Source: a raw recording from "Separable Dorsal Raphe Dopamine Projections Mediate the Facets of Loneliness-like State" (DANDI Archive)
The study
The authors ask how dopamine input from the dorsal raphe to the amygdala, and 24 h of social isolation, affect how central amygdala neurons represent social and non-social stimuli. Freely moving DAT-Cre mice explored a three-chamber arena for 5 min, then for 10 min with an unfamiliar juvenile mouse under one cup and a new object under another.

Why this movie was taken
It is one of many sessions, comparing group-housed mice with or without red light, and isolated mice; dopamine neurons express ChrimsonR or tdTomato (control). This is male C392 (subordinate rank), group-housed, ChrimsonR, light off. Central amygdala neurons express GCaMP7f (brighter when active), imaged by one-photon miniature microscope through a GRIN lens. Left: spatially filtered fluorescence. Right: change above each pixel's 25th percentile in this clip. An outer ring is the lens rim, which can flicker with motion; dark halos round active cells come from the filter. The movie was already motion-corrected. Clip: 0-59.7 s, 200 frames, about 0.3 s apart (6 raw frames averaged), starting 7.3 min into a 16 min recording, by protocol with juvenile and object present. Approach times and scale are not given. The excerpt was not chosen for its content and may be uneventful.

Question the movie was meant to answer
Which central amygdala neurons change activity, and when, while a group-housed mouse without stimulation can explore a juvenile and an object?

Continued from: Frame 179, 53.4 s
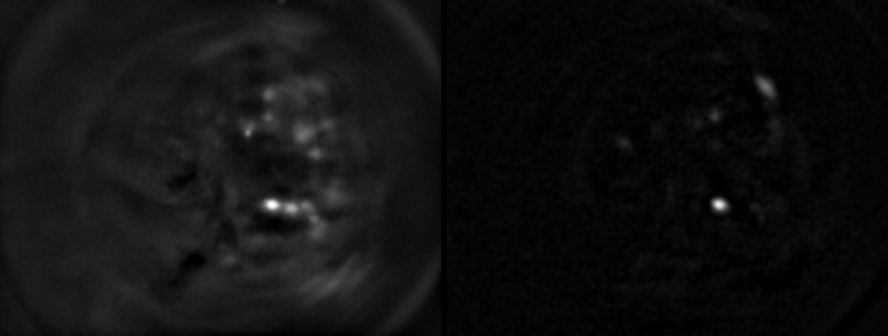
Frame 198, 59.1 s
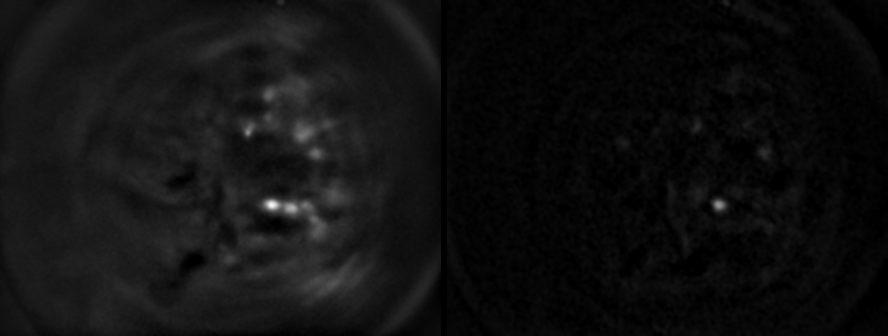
The active set of central amygdala neurons is thinning out, with only weak bursts replacing those that end. The inner row neuron keeps dimming without a new upturn and is still raised at 59.1 s, so about 25 s after its second burst began it is probably still firing, at a falling rate. The elongated source near the rim fades from about 53.7 s and is mostly gone by 57.3 s.

As it fades, a compact soma on the cluster's outer side brightens abruptly by 56.4 to 56.7 s and has lost only about a third of that rise by 59.1 s, which fits a modest burst. A small spot on the upper cluster's inner side, beside the neuron that burst four times, strengthens to about 54.9 s and stays weakly raised, probably a second weakly active cell. The field has shifted slightly from about 56.7 s, but by too little to produce either signal. Faint patches beside the row and the vessel-like gap come with tissue edges, so movement or a weakening filter halo explains them better than firing. The spot in the sparse half holds its place for several seconds and dims only a little, which makes a real neuron there more plausible.

Across the clip, a limited set of cells fired repeatedly and on very different timescales, but without behavioural timing none can be tied to the juvenile or the object.

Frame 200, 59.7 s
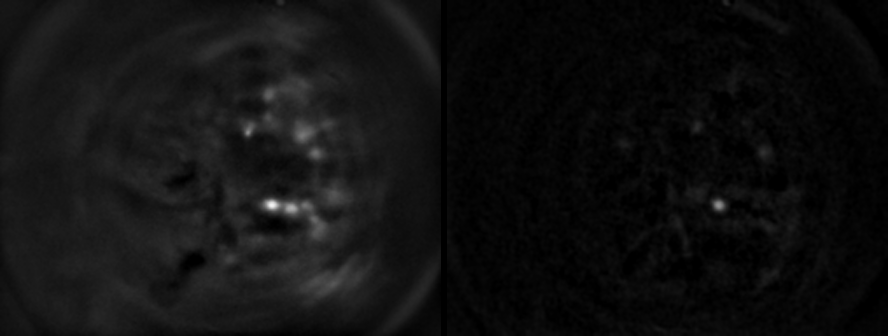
The central amygdala network ends the clip in a quiet state, with no new burst in these last 0.6 s. The inner row neuron holds a compact calcium signal that dims at most slightly, as expected if its firing is still tapering, and its row partners stay at baseline. That persistence in one cell again favours drive or excitability specific to it over input shared across the row.

The outer-side soma, the small upper-cluster spot and the spot in the sparse half all remain faintly raised in place, so residual calcium or weak firing probably continues in them.

Thin lines sharpen along the vessel-like gaps at 59.7 s while the neurons barely change, so a slight brain shift explains them better than firing or a vascular response.

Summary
Central amygdala neurons are mostly GABAergic and inhibit one another; GCaMP7f reports their firing as calcium rises that here usually took 2 to 4 s to halve. Small, changing sets of cells were active, with no network-wide burst, and most of the action came from a few neurons that fired repeatedly. The inner-edge upper-cluster neuron burst four times, from 17.4, 29.1, 40.8 and 51.3 s. A compact flank soma was raised at 0 s and burst again from 23.4 and 42.3 s, with a close neighbour firing at about 8, 11 and 34 s. Outer-side sources also returned: one at 0, 30 and 44 s, another at 10.5, 30 and 47.4 s, and an upper-cluster source at 2 and 20 s. In the brightest row, the inner cell rose weakly near 5.7 s; two neurons then overlapped from 27.6 s but peaked at different times. The inner one rose again alone from 33.6 s, stayed near display saturation for over 10 s, and was still raised at 59.7 s. The elongated rim source faded steadily until about 42 s. Staggered inputs, local inhibition or intrinsic excitability could produce this pattern. Small brain shifts contributed some edges, notably at 5.1, 6.3-7.2, 18.3, 38-39.6 and 42.3-43.2 s.

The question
The movie answers this partly. It shows which cells changed and when: the flank soma and its neighbour, the outer-side sources, the inner-edge upper-cluster neuron with its four bursts, the row pair (27.6-29.7 s) and the inner row neuron alone (33.6 s onward). Sources near the rim and soft patches are less certain because focus or movement could change them. The movie cannot link any cell to the juvenile or the object, since approach times are absent. One unstimulated session also cannot test the effect of dopamine input, isolation or rank.

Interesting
1. The inner row neuron stayed raised for about 26 s while its outer neighbour, which had fired with it at 27.6-29.7 s, quieted. Its final decline took about 10 s to halve, against about 2.4 s after its weak event near 6 s, so continued firing is more likely than slow clearance. It may receive persistent drive or have intrinsic plateau firing. I am fairly confident in the prolonged signal, less in its cause. Unsaturated traces with spike inference, then slice recordings of identified cell types, could test this.

2. The inner-edge upper-cluster neuron burst at intervals of 11.7, 11.7 and 10.5 s, with very unequal sizes. The spacing may reflect repeated visits or sniffing bouts, a slow network rhythm, or chance, since it is only four events in one of many cells. Confidence is low. The full session aligned to approaches and head motion would show whether the interval persists or follows behaviour.

3. Activity often moved between cells, as at 17-20 s, yet the diffuse activity did not rebound when the bursting neuron weakened, and other bursts overlapped. Simple mutual inhibition is therefore not well supported, and in slices of the lateral central amygdala connected pairs were nearly all one-way [PMC5364643]. Confidence is low, because filter halos can mimic suppression. Lagged correlations in unfiltered, demixed data, followed by local GABA-A blockade, could test it.

